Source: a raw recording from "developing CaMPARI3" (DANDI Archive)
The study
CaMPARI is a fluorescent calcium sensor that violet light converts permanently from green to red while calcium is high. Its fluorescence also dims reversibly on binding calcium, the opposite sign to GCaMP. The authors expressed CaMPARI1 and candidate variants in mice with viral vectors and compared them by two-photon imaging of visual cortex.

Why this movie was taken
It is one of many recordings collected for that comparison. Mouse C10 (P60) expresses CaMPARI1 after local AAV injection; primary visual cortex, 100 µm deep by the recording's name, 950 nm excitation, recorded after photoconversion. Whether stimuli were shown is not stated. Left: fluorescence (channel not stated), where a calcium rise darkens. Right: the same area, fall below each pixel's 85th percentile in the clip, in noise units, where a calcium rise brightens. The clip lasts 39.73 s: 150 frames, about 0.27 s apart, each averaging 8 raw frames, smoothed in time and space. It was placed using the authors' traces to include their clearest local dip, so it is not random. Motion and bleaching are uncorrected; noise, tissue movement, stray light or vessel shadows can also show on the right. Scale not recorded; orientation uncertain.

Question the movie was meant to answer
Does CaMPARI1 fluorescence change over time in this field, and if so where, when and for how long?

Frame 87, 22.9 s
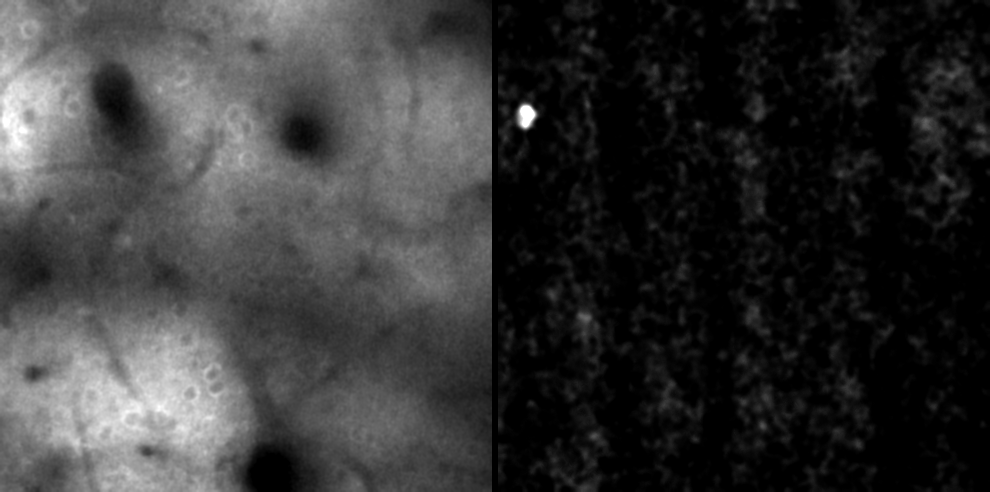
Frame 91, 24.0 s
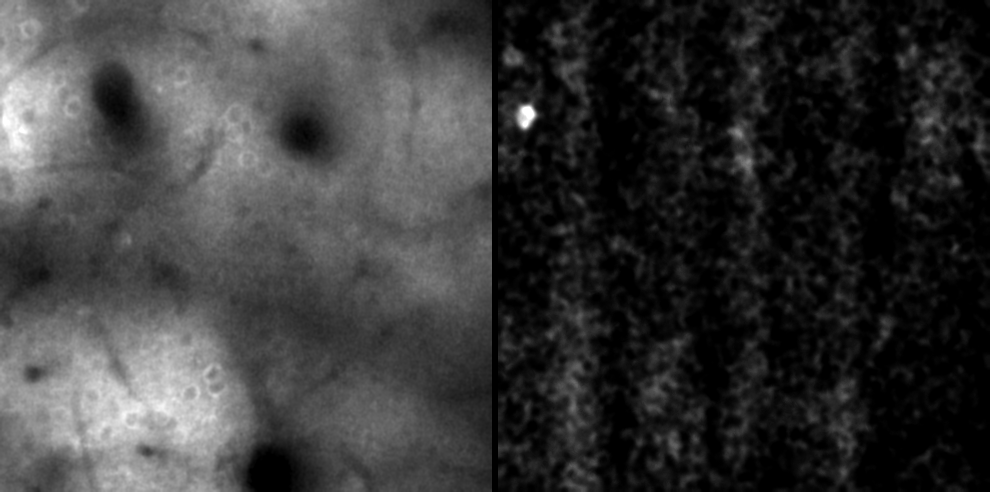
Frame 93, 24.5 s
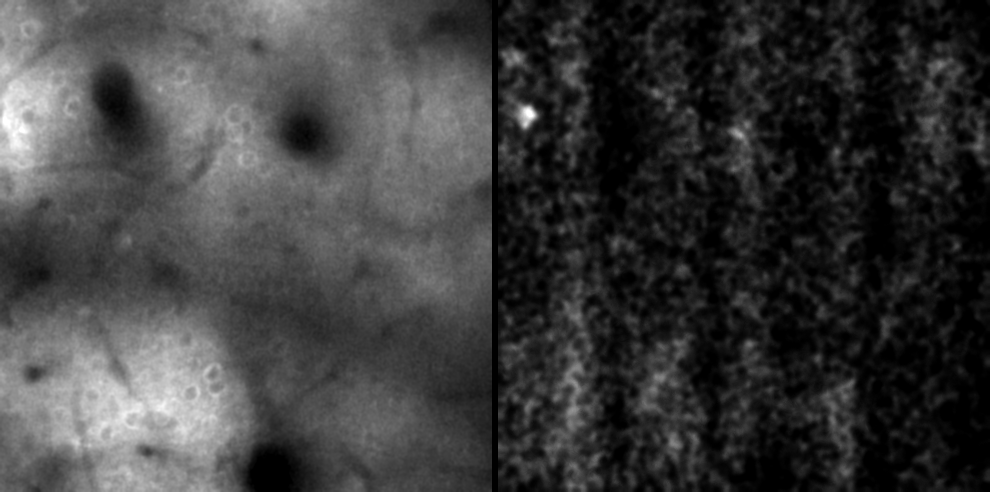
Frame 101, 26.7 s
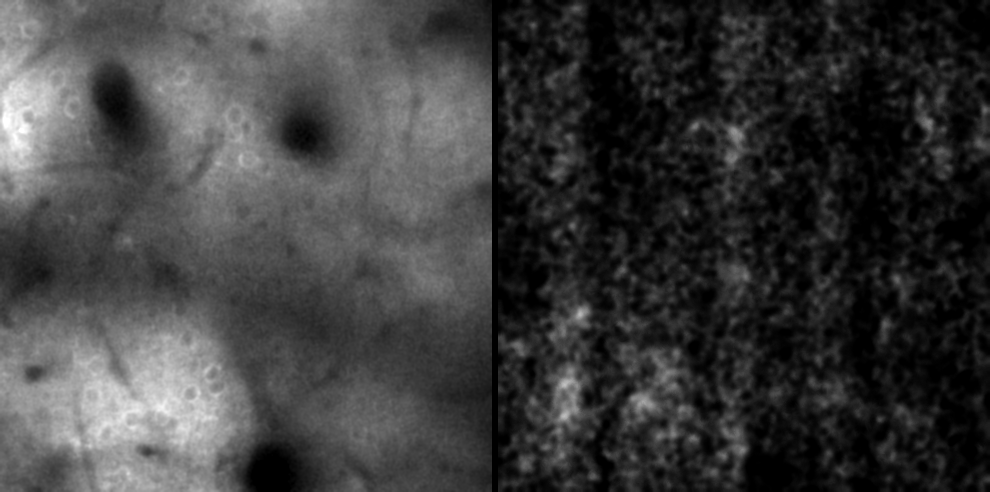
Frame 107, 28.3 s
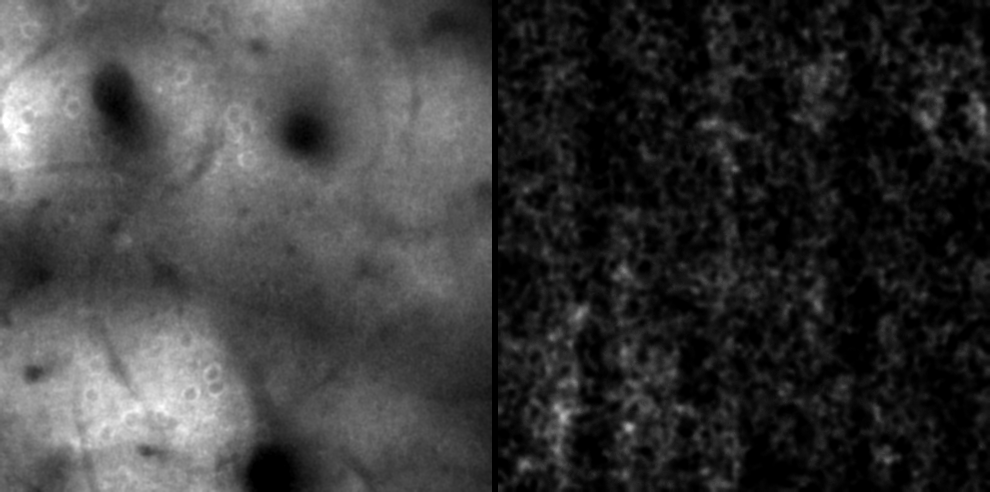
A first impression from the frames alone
Large, isolated and fully reversible calcium dimming that begins before the field-wide fall. Seen: one cell goes from quiet at about 21.6 s to about 15% dimmer at 23.2 s, is near half by 24.5 s and is lost by 26.4 s, while neighbouring cell rings stay quiet. It starts about 2 s before the third field-wide fall and recovers while the surroundings are still dimming, so it cannot be a share of that fall. Known: CaMPARI1 dims on binding calcium and is slow to release it. Inference: a burst outside the probable stimulus phase. The recovery to half in little more than 1 s, against 6-7 s dips in other cells, also makes this the clip's best upper limit on the sensor's off-time in vivo.

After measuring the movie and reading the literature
One neuron fires alone between probable visual stimuli
In a mouse's visual cortex, one nerve cell briefly dimmed by about 15%, the sign of a burst of activity with this sensor, about two seconds before the next probable (unrecorded) visual stimulus and while its neighbours barely changed.

One neuron at the left edge of this field dims sharply while its neighbours hardly change. It is a single event in a single cell. Fluorescence is level until about 21.9 s, falls 14.6% to a minimum at 23.2 s, and returns to its starting value. The difference image is a ring the size of the cell body, and the effect is gone within a few pixels of its edge. No other spot in the field falls even half as far at that moment. Tissue shift is a small fraction of a pixel and focus is steady. Smoothing blurs the timing but cannot create the dip; the clip was, however, chosen because it contains a clear one. Because this sensor darkens on binding calcium, a calcium transient is the natural reading. No calcium-insensitive channel exists to prove it.

Was it driven by a stimulus? There is no log, so this stays an inference. A published protocol for the same kind of recording uses 4 s gratings with 4 or 8 s of grey. On a 12-s clock the steepest whole-field fall lines up in six of six movies, about 8 s into the cycle, and 28 of 43 large local dips begin in the 4 s after that. This cell starts at 6.1 s and peaks at 7.2 s, so it belongs to the 8 of 43 dips that sit in the probable grey interval. Evidence against the clock must be stated: 10 of 27 field falls are off-phase, and if the period is searched for and not taken from the published protocol, the clustering is significant only for the larger falls (p 0.03, or 0.075 without this movie; 0.19 for all falls). The first reader's 'burst outside the probable stimulus phase' is supported at about 75%. A small field decline of about 1% also starts with the cell; only the larger step follows, by about 1.5 s.

The claim about sensor speed did not hold. Recovery to half takes 1.4 s if the falling surround is divided out and 1.9 s if not. Another cell in the same clip takes 1.0 s, and 11 of 14 other large dips recover faster in absolute terms. So this is not the clip's best upper limit. Most of these times are shorter than the 2.4 s implied by purified protein, but temperature and selection could explain that.

No paper for this dataset was found. The nearest opened, PMC9871923, already reports dimming of CaMPARI1 neurons in mouse visual cortex during gratings. What remains is a clean grey-phase example and a probable 12-s clock for an unlabelled archive. The stimulus log would settle both.

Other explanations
1. Stimulus-evoked response of a tuned cell, about 18%. For: no log; the clock is inferred; most large dips (28 of 43) are in the probable grating; smoothing blurs onset. Against: onset about 1.9 s before the shared fall, several times the blur. An 8-s cycle is not supported (R 0.04 for all falls, 0.16 for large ones).
2. Response to the end of the previous grating, about 3%. Against: about 6 s delay.
3. Movement or loss of focus, about 2%. Against: shifts <=0.16 px, steady sharpness, dip restricted to one soma, neighbours unmoved. Not tested in a second channel.
4. Share of the field-wide fall, stripes or laser change, below 1%. Against: about 1% and 2% set against 15%. The field fall itself scales with fluorescence and is near zero in the darkest vessel (slope 0.002), though 0.25-0.32 in two others, so it is not plain stray light. Neuropil calcium, blood flow or excitation change remain untested.
5. A non-neuronal cell, about 3%: promoter not recorded; a 2-3 s, nucleus-sparing soma suits a neuron.
6. A pH or vascular-shadow effect, below 2%: no vessel at the cell and a sharp cell-shaped edge.

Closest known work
Nearest: PMC9871923 (opened in part). CaMPARI1 in mouse V1, 950 nm, 30 frames/s, 4 s gratings with 4 or 8 s grey; some neurons dim during the stimulus. Same sensor, area, settings and sign. Left as new: a single-cell dip placed in the probable grey phase, and per-event recovery times; neither appears in the passages read.
PMC6202339 (opened in part): CaMPARI1 k_off 0.29 per s in purified protein (half-time 2.4 s), different rates in cultured neurons (supplement not read), and CaMPARI2 single-cell traces to gratings in V1. Differs: no in vivo off-time for CaMPARI1 in what was read.
PMC10570384 (opened in part): CaMPARI in freely moving mice, mentions dynamic recording; no such trace in the passages read.
PMC5519560 (abstract only): V1 neuropil responses to gratings are more reliable than somatic ones and coherent across cortex; other indicators.
Fosque et al. 2015, the first CaMPARI paper, was searched for and not found.

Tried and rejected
An 8-s cycle (R 0.04) rejected in favour of 12 s. The first significance for 12 s (p 0.002) ignored the search over periods; a check replaces it. A first version of that check had an arithmetic error in the control map and was discarded. Fits with a free exponential rise were degenerate (amplitude at its bound); a ramp-then-decay model and direct half-times were used instead. Stray light as cause of the field fall was rejected because it scales with brightness. '6-7 s dips in other cells' did not hold as a general contrast: listed full widths were mostly 1.3-5.7 s.

